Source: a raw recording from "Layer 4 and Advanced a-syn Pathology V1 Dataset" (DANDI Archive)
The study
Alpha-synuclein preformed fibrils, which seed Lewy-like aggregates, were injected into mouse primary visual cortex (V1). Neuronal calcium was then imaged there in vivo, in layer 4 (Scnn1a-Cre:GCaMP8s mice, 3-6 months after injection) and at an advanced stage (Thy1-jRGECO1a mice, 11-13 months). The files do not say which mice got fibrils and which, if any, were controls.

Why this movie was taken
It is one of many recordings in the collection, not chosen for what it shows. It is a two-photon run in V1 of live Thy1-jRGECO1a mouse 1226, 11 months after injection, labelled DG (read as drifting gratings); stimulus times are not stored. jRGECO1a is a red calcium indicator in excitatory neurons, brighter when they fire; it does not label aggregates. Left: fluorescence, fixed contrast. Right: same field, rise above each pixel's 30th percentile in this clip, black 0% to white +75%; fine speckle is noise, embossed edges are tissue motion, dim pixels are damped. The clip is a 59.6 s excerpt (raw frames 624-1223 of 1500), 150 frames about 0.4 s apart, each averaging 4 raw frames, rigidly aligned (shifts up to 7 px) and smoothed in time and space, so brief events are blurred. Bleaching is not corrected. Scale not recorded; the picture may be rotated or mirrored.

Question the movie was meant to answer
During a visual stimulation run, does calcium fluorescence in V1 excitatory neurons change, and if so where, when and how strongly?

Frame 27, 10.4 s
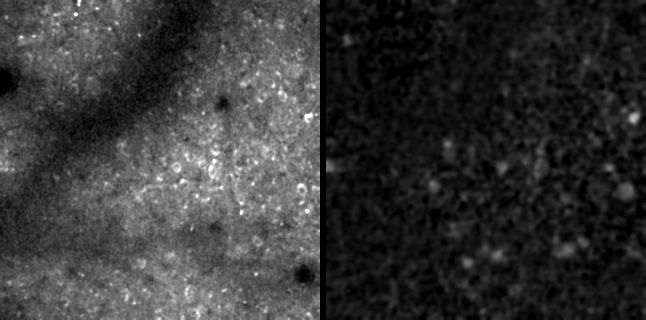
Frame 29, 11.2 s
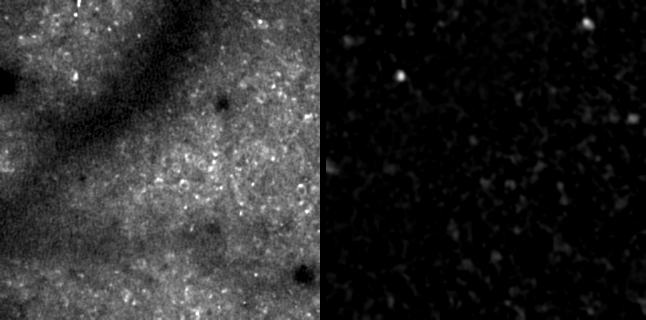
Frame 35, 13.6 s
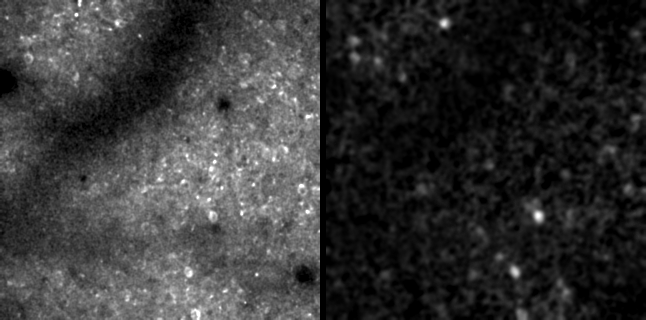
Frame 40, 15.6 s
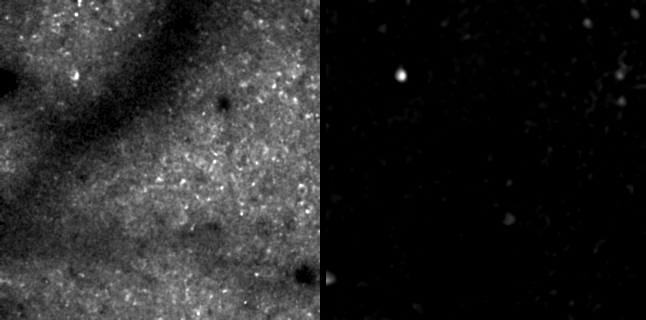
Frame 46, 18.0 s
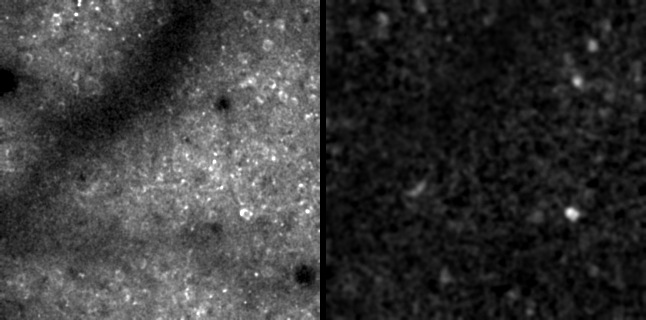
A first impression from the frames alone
The same small ensemble seems to return every ~12 s, a longer cycle on top of the 4 s neuropil rhythm. Frames: near 22.0-22.8 s the elongated mid-field cell, near-edge soma, far-corner cell and corner ring beyond the band are active together. At 10.0-10.4 s weaker signals sit at the elongated and near-edge sites. At 34.0-35.2 s the near-edge soma is strong again, with a weak patch at the elongated site. At 46.0-46.4 s the elongated site, far-corner cell and corner ring are active together. The notes report the 4 s beat but treat group membership as simply changing. Inference: spacing of about 12 s (three beats) suggests a short list of repeating conditions, such as grating directions, or a replayed internal sequence. Limits: the 10.4 and 35 s signals are weak, the near-edge soma is missing at 46.4 s after the plane moved, the elongated cell is also bright at 42-44 s, and some matches come from selected frames.

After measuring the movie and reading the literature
Four neurons coincide once, without reliable 12-second repeats
Four bright neurons in mouse visual cortex were all active together in only 1 of 15 four-second periods; three of the four were active at two later times 12 s apart, but not the same three, and 80 active sites showed no detectable 12-second repeat.

The deciding test, the full recording against stimulus order, cannot be run here. Within the 60 s available, the proposed ensemble does not return as a fixed group.

Cells preferring the same grating should fire together each time it appears. The reader proposed that four cells do so every 12 s. All four are active in 1 of 15 four-second cycles, near 22 s. At the other three proposed times 0, 3 and 3 of 4 are active, and the threes differ: the ring is present and far-corner below threshold at 34 s, the reverse at 46 s. Two of the three at 34 s peak 1-2 s away from the supposed event.

Some measurements favour the claim. The cycles at 22, 34 and 46 s do have the three highest counts; four cycles picked at random do as well 3.4% of the time, or 12.6% once the cycle that suggested the cells is left out. Among 80 automatically found sites, 13 are active at 22 s, and 4 and 6 of them are active again at 34 and 46 s. But 4 and 6 are also active at 18 and 42 s, off schedule, and only 1 at 10 s. Those cells look generally more active, not periodic. A nominal waveform result (p=0.0225) is matched by a movie without a clear 4 s beat.

The most useful population test, grouping cycles by three, finds nothing (p=0.95) yet recovers a planted four-cell ensemble in 6 of 6 trials. Peak-response similarity is also negative, but finds a planted four-cell group in only 1 of 6, so it says little about small groups. No test covers incomplete returns.

Whole-field brightness does carry a 12 s component here (p=0.005-0.031 over nine settings), and pixel maps a small one (p=0.017 uncorrected). It is seen in 1 of 6 movies by the brightness test and rests on five cycles. Its cause is untested; chance, state or vascular modulation would do.

The 4 s beat is firmer: 3 of 5 grating movies, two mice, 0 of 1 spontaneous. Its phases on the raw frame clock are 8.1, 7.6 and 5.2 of 40 despite unrelated clip starts. I infer trial timing; stimulus times are not stored. Movies 583 and 643 do not show it clearly. Two grating movies, 629 and 524, also resemble themselves 32 s later, as eight 4 s trials would, but this movie does so only weakly, whole-field brightness does not, and the map contrast was nominally positive in the spontaneous run too. It remains a lead.

Nearest opened work is PMC8376248, on recurring V1 ensembles with variable members. Nothing new is established, and nothing here bears on fibril pathology, since treatment is unknown.

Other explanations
Test that would decide, NOT RUNNABLE here: all 1500 raw frames with stimulus order, plus a spontaneous run in the same field.

1. Repeating three-condition list (12 s): about 5%. For: whole-field 12 s; main-movie map peak; four-cell counts. Against: F-test with working positive control p=0.95; 629, same mouse and age, p=0.19 whole-field, 0.34 ROI, 0.50 map.

2. Eight-item list (32 s): about 50% as a description of 629 and 524, a lead only. For: ROI p=0.0005 and 0.0015; map contrast 0.0007 and 0.0003; local peak 0.017 and 0.016, uncorrected over 8 lags. Against: this movie ROI 0.023, map 0.31, local peak 0.20, modulo-8 median p=0.43; 583 negative (0.56, 0.25, 0.52); whole-field 32 s not significant in any movie (0.075-0.97); map contrast nominally positive in 643 (0.012) and the spontaneous run (0.039), though their local peaks are not (0.16 and above 0.3). Clips hold fewer than two such cycles.

3. Internal replay: about 2%. No fixed membership; firing order within events was not tested.

4. Arousal, vascular or brightness modulation behind the whole-field 12 s component: about 30%; chance about 50%. Not testable, no pupil, running or vessel data.

5. Axial motion hiding the ring at 46 s: possible. Correlation dips at 43-44 s and the ring looks fainter later. Would not explain 10.4 s.

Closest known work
Nearest opened: PMC8376248 (keyword passages): V1 ensembles with repeated gratings; single-cell responses vary across identical repeats and ensembles recur. Same: coactive groups with changing members. Differs: GCaMP6, single-orientation gratings, no 12 s cycle.
PMC6181368 (keyword passages): Thy1-jRGECO1a V1, anesthetized, eight-direction gratings, tuned cells. Differs: stimulus known, no recurrence analysis.
PMC6448874 (keyword passages): V1 tuning, eight directions, 3 s grating and 5 s gray, random order. Differs in timing and order.
PMC8643497 (keyword passages, a check, only references returned): from its abstract, intrastriatal fibril seeding and cortical dysfunction.
Left as new: nothing established.

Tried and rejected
Neuropil as the cause of the strong single-cell events: rejected, they survive full subtraction. ROI cycle-maximum similarity: negative, but insensitive to four cells. Per-cell F-tests modulo 2-8: all p>0.4; modulo 3 passes its positive control, the others have none. Cell matching with 629 and 643: different fields.

Processing: 4-frame averaging divides the 40-raw-frame beat exactly, and alignment, smoothing and fixed contrast have no known 12 s step. I used the left panel with gamma inverted (0.1% of pixels saturated), so the percentile baseline of the right panel plays no part. Smoothing blurs brief events and can merge onsets within about 1 s, which helps coincidences look simultaneous. EXCERPTING matters most: 600 of 1500 frames, five 12 s cycles, fewer than two 32 s cycles, can produce an apparent long period by chance. Imaging at about 10 Hz could alias a fast body rhythm into a slow one; this was not tested, but a shared frame-clock phase across two mice makes it unlikely for the 4 s beat.

